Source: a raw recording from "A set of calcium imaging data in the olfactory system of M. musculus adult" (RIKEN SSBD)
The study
In vivo two-photon GCaMP imaging of the adult mouse olfactory system, from sensory neurons to mitral/tufted cells. The collection compares activity during different nasal airflows (natural breathing, artificial sniffing, continuous flow) and during odors at several dilutions.

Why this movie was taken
It is one trial of many, not chosen for what it shows. It films the olfactory bulb of a living mouse; the signal is inferred to come from mitral/tufted cell dendrites in glomeruli. GCaMP (variant not recorded) brightens when calcium rises. From file labels, the odor is inferred to be 'Hex' (hexanoic acid or hexanal) at 1:100, with continuous airflow replacing sniff pulses; the odor itself may be pulsed. Stimulus times are not recorded; odor onset near 54 s is only inferred from sampled trials of the series. Both panels show the same 509 x 24 µm strip (0.66 µm per pixel, enlarged 3x). Top: lightly smoothed fluorescence. Bottom: dF/F against the 47-52 s mean, 4 µm blur: black no change, red to yellow to white increases, blue to cyan decreases. The 207 frames, 0.106 s apart, each average 3 scans and cover 47.0-68.8 s of a 76 s recording. Motion and bleaching are uncorrected and detector offset is not subtracted.

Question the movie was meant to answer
Does calcium change along this strip during the odor trial under continuous airflow, and if so where, when and in which direction?

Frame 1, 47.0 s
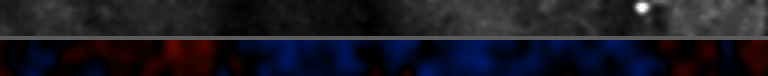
Mitral and tufted cells, the output neurons of the mouse olfactory bulb, probably supply this signal through their dendrites. Each principal cell usually sends one apical tuft into a single glomerulus, where axons from sensory neurons sharing one odorant receptor release glutamate onto it. Firing and synaptic input let calcium into the tuft, and GCaMP brightens. Periglomerular and short-axon cells add inhibition within and between glomeruli, so an odor can excite some tufts and suppress others. Airflow matters as well: sniffing normally delivers odor in pulses and, in other work, mechanically drives sensory neurons and paces the bulb. Constant flow should remove that rhythm, so the trial asks what odor does without it.

The bulb is now in its pre-odor resting state, if the inferred onset is right. Neuropil glows faintly in broad stretches, likely glomeruli, separated by a dim gap about 100 µm wide with little labelled dendrite. One compact, very bright body about 10 µm across may be a tufted or other juxtaglomerular cell soma, though brightness alone does not show activity. Calcium sits close to the baseline mean, with only weak, patchy deviations both ways; a single frame cannot separate spontaneous activity from noise or slight tissue motion.

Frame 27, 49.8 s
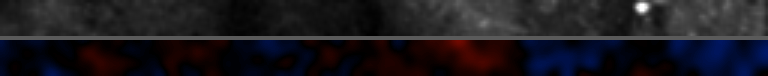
The bulb stays at rest, with no sustained rise anywhere and no rhythm shared along the strip, as expected before odor under constant airflow. Small changes come and go in separate patches. Neuropil beyond the bright soma brightens weakly around 47.4 s, fades over about a second and is slightly below baseline by 49.8 s, when neuropil between the dim gap and the soma is slightly raised instead.

Each patch spans roughly 60-70 µm, and its edges partly follow the borders of the resting neuropil. That would fit spontaneous input reaching one glomerulus at a time, since tufts sharing a glomerulus receive the same receptor neurons' input and are coupled by gap junctions and glutamate spillover. Noise or slight tissue movement remains possible at this amplitude. The later dip need not mean inhibition, because the baseline average includes the earlier rise. The soma shows no clear change.

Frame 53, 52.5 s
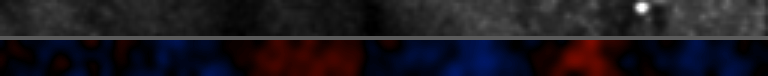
The bulb is still at rest before the inferred odor onset, but its spontaneous fluctuations now look more clearly organized by glomerulus. The neuropil stretch between the dim gap and the soma is slightly low around 50.4 s, rises by up to about 17% across its full width at 50.7-51.0 s, fades by 51.3 s and is slightly low again at 52.5 s. Roughly 90 µm of it moves as one unit. The adjoining stretch nearer the soma rises about 0.2 s later, from 50.9 to 51.4 s, so the two overlap at 51.1 s while their shared border stays in place.

Such borders favour brief synchronous input to tufts sharing a glomerulus over random noise. Tissue movement in depth could still contribute. A small delay between neighbours may mean separate receptor inputs, or nothing more than chance, and gives no sign of lateral inhibition. No common rhythm appears, and the soma stays steady.

One correction: the dim gap probably contains a weakly labelled glomerulus, because about 75 µm of it brightens as a unit at 52.5 s, between darker edges. Its low baseline could exaggerate that rise.

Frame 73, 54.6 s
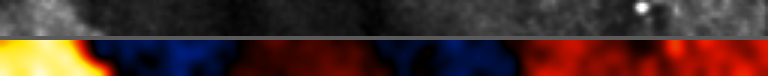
Odor has probably reached the nose, and one glomerulus now responds strongly. The tufts in the glomerulus at the end of the strip farthest from the soma sit at baseline through 54.4 s, begin to fill at 54.5 s and have roughly doubled their signal by 54.6 s, far beyond any earlier fluctuation. The rise fills about 60-75 µm and stops at a sharp, slanted edge, probably the glomerular border. Receptor neurons tuned to this odor are likely releasing glutamate onto these tufts together, letting calcium in through NMDA receptors and voltage-gated channels. Tissue movement is an unlikely cause, since structures elsewhere hold their positions.

The neuropil on both sides of the soma also rises, by about 20%, nearly twice its largest resting rise. Beyond the soma the rise starts with the end glomerulus at 54.5 s, while on the near side it reverses a dip that lasted from 54.2 to 54.5 s. Weaker or slower odor drive is therefore likely at both. The soma itself shows no clear change. A dip beside the active glomerulus only just exceeds resting flicker, so it does not yet show lateral inhibition.

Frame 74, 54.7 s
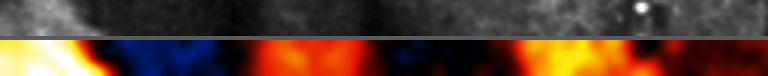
The odor response now spreads to more glomeruli, each switching on as a unit. Within about 0.1 s, tufts in the weakly labelled glomerulus of the dim gap go from barely raised to clearly active across about 70-75 µm, strengthening the case that a glomerulus lies there. The stretch nearest the soma, weakly raised before, climbs more strongly, while the first glomerulus brightens further. Raw fluorescence rises too.

The neuropil between these active zones does not follow: beside the end glomerulus it lies about 8% below baseline, and between the dim gap and the near-soma stretch it stays at baseline. Calcium is therefore not spreading as a wave through neighbouring tissue. Separate receptor inputs, probably with different odor sensitivities, fit this staggered recruitment better; local inhibition could also delay some tufts, and GCaMP blurs exact timing. Uneven labelling and the unsubtracted offset prevent ranking the responses by dF/F.

Beyond the soma, the weak rise is already fading. It exceeded resting fluctuations and began with the end glomerulus, so it was probably a brief odor response that ended first, whether through weak drive or early inhibition. The soma shows no clear change.

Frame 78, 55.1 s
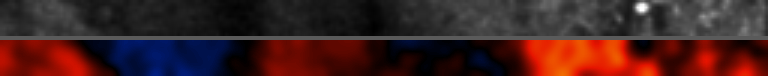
The first odor response is proving brief: the activated tufts are already losing calcium, in the order they were recruited. The end glomerulus peaks near 54.7 s, the dim-gap glomerulus near 54.8 s and the stretch beside the soma at 54.8-54.9 s. By 55.1 s the first two are only modestly raised, while the third holds more signal. Local inhibition may curtail the burst, but a short odor pulse or receptor neuron adaptation would look similar.

Beyond the soma, neuropil does the opposite. It falls below baseline while its neighbour peaks, deepens until 55.0 s, then rebounds within about 0.1 s as bright specks, perhaps individual tufts, stand out. This uniform dip, stopping sharply near the steady soma, probably reflects inhibition of ongoing activity, followed by rebound or delayed odor drive; movement in depth is a weaker alternative.

The neuropil beside the end glomerulus stays slightly low throughout, making weak suppression there more plausible than flicker.

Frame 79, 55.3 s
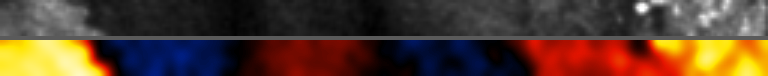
The end glomerulus is firing again. Its tufts had nearly lost their calcium signal by 55.1 s but refill within about 0.1 s, up to the same slanted border, so the odor has produced at least two bursts. Lasting receptor neuron adaptation now fits poorly; a new odor pulse, residual airflow rhythm, or recurrent inhibition releasing the tufts could each restart them.

Tufts beyond the soma join this second burst strongly across at least 75 µm, in raw fluorescence too, with specks brightening in place. Their upstroke had begun by 55.1 s, while the end glomerulus was still at its trough, so they run slightly ahead. Such a rise probably means excitatory drive, perhaps helped by release from inhibition, rather than rebound alone or tissue movement.

The stretch on the near side of the soma meanwhile keeps losing calcium, and the dim-gap glomerulus stays weakly raised, so glomeruli are not locked together. Neuropil beside the end glomerulus remains about 8% low, consistent with weak suppression. The soma still shows no clear change.

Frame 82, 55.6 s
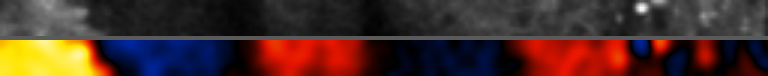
The second odor burst passes through the glomeruli in the same order as the first. The end glomerulus peaks around 55.4-55.5 s and is starting to lose calcium by 55.6 s. Tufts in the dim-gap glomerulus refill about 0.1 s behind it, peaking near 55.5 s. The stretch on the near side of the soma sags, then turns slightly upward last, at 55.6 s. Upstrokes and peaks repeat after about 0.65 s in each glomerulus, which suggests a shared rhythm with stable delays. No such beat ran through the bulb before odor, so pulsed odor fits better than a residual airflow rhythm; inhibitory feedback within the bulb could also contribute, and two cycles are few.

Tufts beyond the soma run ahead of this sequence: they were already falling from 55.3 s and reach baseline by 55.6 s, the bright specks fading last in place. Falling drive and calcium clearance suffice, though inhibition may help, since the same stretch dipped in the first cycle. Neuropil beside the end glomerulus stays low through both bursts, favouring sustained weak suppression. The soma dips faintly at 55.6 s, in one frame only.

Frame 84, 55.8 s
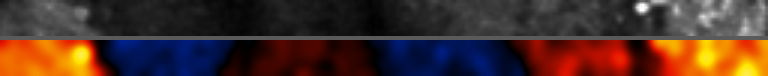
The tufts beyond the soma fire again, leading what may be a third cycle. Their calcium slips below baseline at 55.7 s, then jumps across the whole stretch within about 0.1 s. Raw fluorescence rises too, and the bright specks brighten in place beside a steady soma, which argues against tissue movement. Synchronous receptor neuron input probably drives so fast and uniform a rise, with gap junctions and spillover helping to recruit the tufts together. Their upstrokes at 54.5, 55.2 and 55.7 s now recur about every 0.6 s, which makes the weak rise at onset the first beat. The dip before each upstroke could be inhibition, or simply the trough of rhythmic input.

The other glomeruli are between bursts. The dim-gap glomerulus is nearly back to baseline and the stretch near the soma has passed a small peak, but the end glomerulus levels off well above its previous trough, perhaps because calcium accumulates between bursts. Neuropil between the dim gap and the near-soma stretch falls slightly further below baseline, probably weak suppression.

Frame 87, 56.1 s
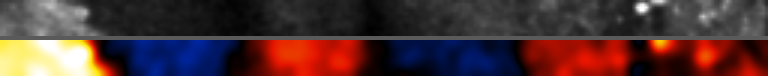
The third odor burst is now running through the glomeruli in the familiar order. Tufts beyond the soma peak near 55.9 s and are already emptying when the end glomerulus, which jumped within about 0.1 s, peaks at 56.0 s. The dim-gap glomerulus is barely active at 55.9 s and refills by 56.1 s, while the near-soma stretch dips slightly and then edges up. A third repeat makes a shared rhythm with glomerulus-specific delays more convincing. Its 0.6 s period is slower than the 2-4 Hz breathing reported for anaesthetized rodents (PMC7378796), and equals the artificial sniff used in sister trials. In those trials the bulb beats every 0.6 s even before odor; here it did not, so the beat probably arrives with odor pulses rather than with residual airflow alone. The delays could reflect receptor sensitivity or local inhibition.

Beyond the soma, calcium clears fastest from diffuse neuropil and lingers in the specks and in a compact bright structure beside the soma, perhaps larger dendrites or another cell body that clears calcium more slowly. Both low stretches remain low, consistent with continuing weak suppression.

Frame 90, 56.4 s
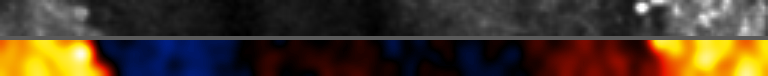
A fourth burst is starting, again about 0.6 s after the last in the tufts beyond the soma. Their diffuse neuropil dips below baseline at 56.2 s, recovers in patches by 56.3 s, then fills with calcium across the whole stretch by 56.4 s. The end glomerulus drains until 56.3 s and is refilling in the same frame. Its usual lag persists: tufts beyond the soma have already matched their earlier peaks, while the end glomerulus has reached only about half of its own, so it is roughly 0.1 s behind. The regular beat and stable delays favour rhythmic receptor neuron input, probably from pulsed odor.

As the end glomerulus empties, a compact body about 10 µm wide at its slanted border holds calcium longest. This is probably a juxtaglomerular cell soma, where a low surface-to-volume ratio slows calcium clearance.

The third burst meanwhile finishes elsewhere: the dim-gap glomerulus fades by 56.3 s, and the near-soma stretch peaks around 56.2-56.3 s, then declines. Neuropil beside the end glomerulus stays low, but the other low stretch drifts back toward baseline, so any suppression there is less sustained.

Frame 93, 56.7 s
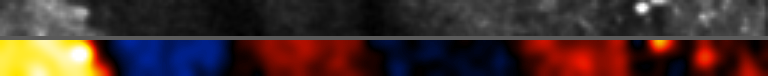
The fourth burst passes from one glomerulus to the next. Tufts beyond the soma peak at 56.4 s and empty almost to baseline by 56.7 s, while the end glomerulus keeps filling, peaks around 56.5-56.6 s and only then declines. The leading tufts again run about 0.1 s ahead at the upstroke, and they also lose calcium sooner. Receptor neurons with different sensitivities could set the lead, and inhibition or shorter drive may cut the leading burst short.

The dim-gap glomerulus peaks at 56.6 s, at less than half its first response, and the near-soma stretch strengthens with it and stays raised at 56.7 s, without its earlier sag.

Calcium again lingers in the specks, the compact structure beside the soma and the body at the end glomerulus's border, supporting slower clearance in thicker compartments. Neuropil beside the end glomerulus stays below baseline throughout, as sustained weak suppression would predict; the other low stretch is only faintly reduced.

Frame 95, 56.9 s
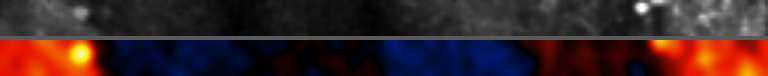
A fifth burst begins in the tufts beyond the soma, 0.6 s after the fourth. Their diffuse neuropil slips below baseline at 56.8 s while the specks stay slightly raised, then calcium jumps across the whole stretch by 56.9 s. Raw fluorescence rises too, with the specks in place. This repeated dip and upstroke still favours rhythmic, synchronous receptor neuron input, although inhibition could deepen the trough.

The end glomerulus is still emptying as these tufts refill, so the lead of the tufts beyond the soma is plain again. The compact body at the end glomerulus's border again holds calcium longest. The dim-gap glomerulus returns almost to baseline, and the near-soma stretch weakens.

Neuropil beside the end glomerulus becomes less depressed as that glomerulus empties, from about 15% to 4% below baseline. Some of its suppression may therefore be lateral inhibition linked to each burst, on top of a steadier loss. The other low stretch instead falls further, so any suppression differs between sites.

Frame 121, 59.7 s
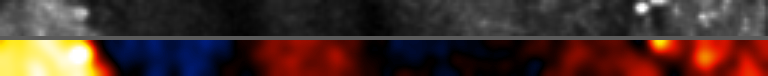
The odor response keeps strict time: the fifth to ninth bursts run through the glomeruli, one every 0.6 s. Tufts beyond the soma start each at about 57.0, 57.5, 58.2, 58.8 and 59.3 s, the end glomerulus follows about 0.1 s later and the dim-gap glomerulus about 0.1 s after that. Such regularity points to an external clock, probably odor pulses, rather than feedback within the bulb.

The glomeruli adapt differently. The end glomerulus and tufts beyond the soma refill to nearly the same peaks each time and drain to similar troughs, so their calcium is not piling up. The dim-gap glomerulus falls from above 50% in the first burst to about 12-20%, and the near-soma stretch, once at 85%, now rarely exceeds 10%. Receptor adaptation, glomerulus by glomerulus, or growing local inhibition could explain the loss. The border cell barely empties between bursts, as a soma that clears calcium slowly should.

Neuropil beside the end glomerulus stays about 8% low, dipping slightly more with each burst, which fits sustained suppression with a small burst-linked part. The other low stretch has settled about 5-6% low.

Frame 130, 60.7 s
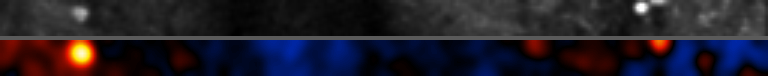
A tenth burst runs through the glomeruli, and then the rhythm stops. Tufts beyond the soma empty almost to baseline at 59.9 s, then fill abruptly by 60.0 s, probably through synchronous receptor neuron input. The end glomerulus refills about 0.1 s behind them and peaks at 60.1 s, and the dim-gap glomerulus follows weakly at 60.2-60.3 s, so the old order holds.

Calcium then drains everywhere. Tufts beyond the soma drop below baseline by 60.5 s and remain there at 60.7 s, although the 0.6 s beat predicted a new upstroke near 60.6 s. The end glomerulus nears baseline and the dim-gap glomerulus dips below it. After ten punctual beats a missed one probably means that odor drive has ended. The compact body at the end glomerulus's border stays bright, consistent with slower somatic clearance.

Neuropil beside the end glomerulus, low until 60.4 s, returns to baseline as that glomerulus empties. This allows activity-linked lateral inhibition, though the shared loss of odor drive could lift suppression too.

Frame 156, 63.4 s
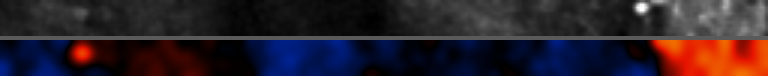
The glomeruli have parted company, probably because the odor has ended. Tufts beyond the soma, below baseline at 60.7 s, refill gradually over about a second to roughly 40% by 61.6 s and stay raised through 63.4 s, in raw fluorescence too, easing around 63.1 s. The climb is slow and the 0.6 s beat is gone, so this is not a continuation of the bursts. Release from inhibition after odor, or lingering odor on sensitive receptor neurons, could sustain this firing; in other work, responses to odor offset and inhibited responses probably arise within the glomerular circuit rather than in receptor input (PMC3578271).

The end glomerulus stays slightly low from 60.9 s, and the dim-gap and near-soma glomeruli remain near or below baseline. They have probably lost drive; inhibition or bleaching may add to the small deficits. Neuropil beside the end glomerulus, long depressed, becomes weakly but steadily raised by about 6%, fitting rebound from real suppression.

The compact body at the end glomerulus's border fades gradually over nearly three seconds while the tufts around it are already empty, strengthening the case for slow somatic clearance.

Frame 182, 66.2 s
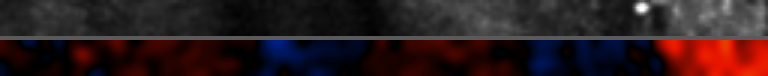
The bulb is settling toward its resting state, although tufts beyond the soma remain active. Their calcium wanes from 63.4 s to a low at 65.2 s, still above baseline, then partly rebuilds by 66.2 s, with raw fluorescence following. Renewed input must therefore contribute, not just slow clearance of earlier calcium. Lingering odor or reduced inhibition could maintain it.

At 65.2 s, neuropil between the dim gap and the near-soma stretch brightens across its full width, then fades by 65.4 s. It did the same before odor, so spontaneous input to that glomerulus is probably visible again.

The end glomerulus recovers to about baseline, so bleaching alone cannot explain its earlier deficit. Neuropil beside it stays weakly raised for seconds, long for a simple rebound; lasting disinhibition is possible.

The compact body at their border is close to baseline six seconds after the last burst. Its calcium has declined smoothly since odor ended, losing about two thirds every 2-2.5 s, with no fresh upstroke. Slow clearance from a heavily loaded soma therefore suffices, although gradually waning firing could slow the fall.

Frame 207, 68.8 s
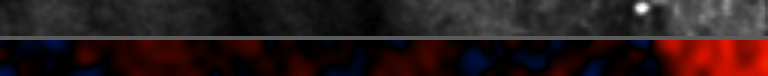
The bulb has largely returned to its resting pattern, except that tufts beyond the soma still fire in an irregular way. Their calcium rises at 67.0 s, sinks by 67.3-67.5 s, recovers partly, reaches its lowest level at 68.4-68.5 s and refills by 68.8 s without falling to baseline. Input must keep renewing it; lingering odor, reduced inhibition or a shift in spontaneous drive are all possible.

Glomerulus-wide resting fluctuations continue. Neuropil between the dim gap and the near-soma stretch brightens as a unit at 67.4-67.5 s, and the near-soma stretch does so at 68.3-68.4 s; both fade quickly. These two rises fall in lows beyond the soma, but smaller rises of the first stretch at 66.4 and 66.8 s do not, so mutual inhibition is not supported and the sites probably fluctuate independently.

Neuropil beside the end glomerulus stays about 5% raised to the end, so its post-odor disinhibition, if that is the cause, outlasts eight seconds. The border cell is almost back to rest. The end and dim-gap glomeruli finish near baseline, arguing against strong bleaching.

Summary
Mitral and tufted cell dendrites probably carry this signal. In each glomerulus they receive glutamate from receptor neurons of one odorant type, while local interneurons can suppress them. From 47 to 54.4 s the bulb rested, with weak, patchy fluctuations that often followed glomerulus-like borders and no shared rhythm. At 54.5-54.6 s, near the inferred odor onset, tufts in the end glomerulus filled steeply with calcium and those beyond the bright soma weakly; the dim-gap and near-soma glomeruli followed by 54.7 s, and tufts beyond the soma responded strongly by 55.3 s. Ten bursts then ran at a steady 0.6 s, first beyond the soma, about 0.1 s later in the end glomerulus, and about 0.1 s later again in the dim gap. The end glomerulus and tufts beyond the soma kept their strength, while the dim-gap and near-soma responses shrank. Neuropil beside the end glomerulus stayed about 9% low, consistent with suppression. The last burst came at 60.0-60.3 s, and the rhythm stopped at once. The end and dim-gap glomeruli went quiet, probably because odor ended, while tufts beyond the soma rose again slowly and stayed active, without the beat, to 68.8 s. The bright soma barely changed throughout.

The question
Yes for where, when and in which direction; the cause is inferred. Calcium changes in separate glomerulus-sized zones. It rises in the end, dim-gap and near-soma glomeruli and beyond the soma from 54.5-54.7 s, in ten bursts until about 60.3 s; beyond the soma it is still raised at 68.8 s. It falls by about 9% beside the end glomerulus throughout the odor, well beyond resting flicker, and by about 5%, later and less steadily, between the dim gap and the near-soma stretch. Stationary structures and raw fluorescence support the large rises, and two trials with the same odor under periodic airflow show the same pattern of rises and falls. Without recorded odor, airflow or breathing times, or a no-odor trial, the movie cannot prove odor caused these changes. Uneven labelling and the unsubtracted offset prevent ranking response strength.

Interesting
1. Bursts persist despite continuous airflow, every 0.6 s and with stable delays between glomeruli. Under periodic airflow the same tissue beats at 0.6 s before, during and after odor; here it beats only during odor. Continuous flow seems to remove the airflow-driven rhythm, so odor pulses probably pace the bursts, and residual breathing is unlikely. I am confident of the rhythm and the order, less of the pacemaker. Recording breathing and odor concentration at the nose would settle it; blocking inhibition locally would show what sets the lags.

2. Tufts beyond the soma rise slowly and stay active after the other glomeruli fall quiet, while neuropil beside the end glomerulus turns from low to raised. Lingering odor or disinhibition could explain both; in other work offset and inhibited responses probably arise within the glomerular circuit (PMC3578271). The activity is clear and recurs in the two other trials; its cause is a guess. Blank trials and imaging of receptor axon terminals would show whether input persists.

3. A compact body at the end glomerulus's border, probably a juxtaglomerular soma, gains calcium with the bursts, barely empties between them, then fades smoothly, losing about two thirds every 2-2.5 s. Slow somatic clearance suffices; persistent firing is not needed, though it cannot be excluded. Targeted electrical recording during imaging, plus cell-type labelling, would test this.

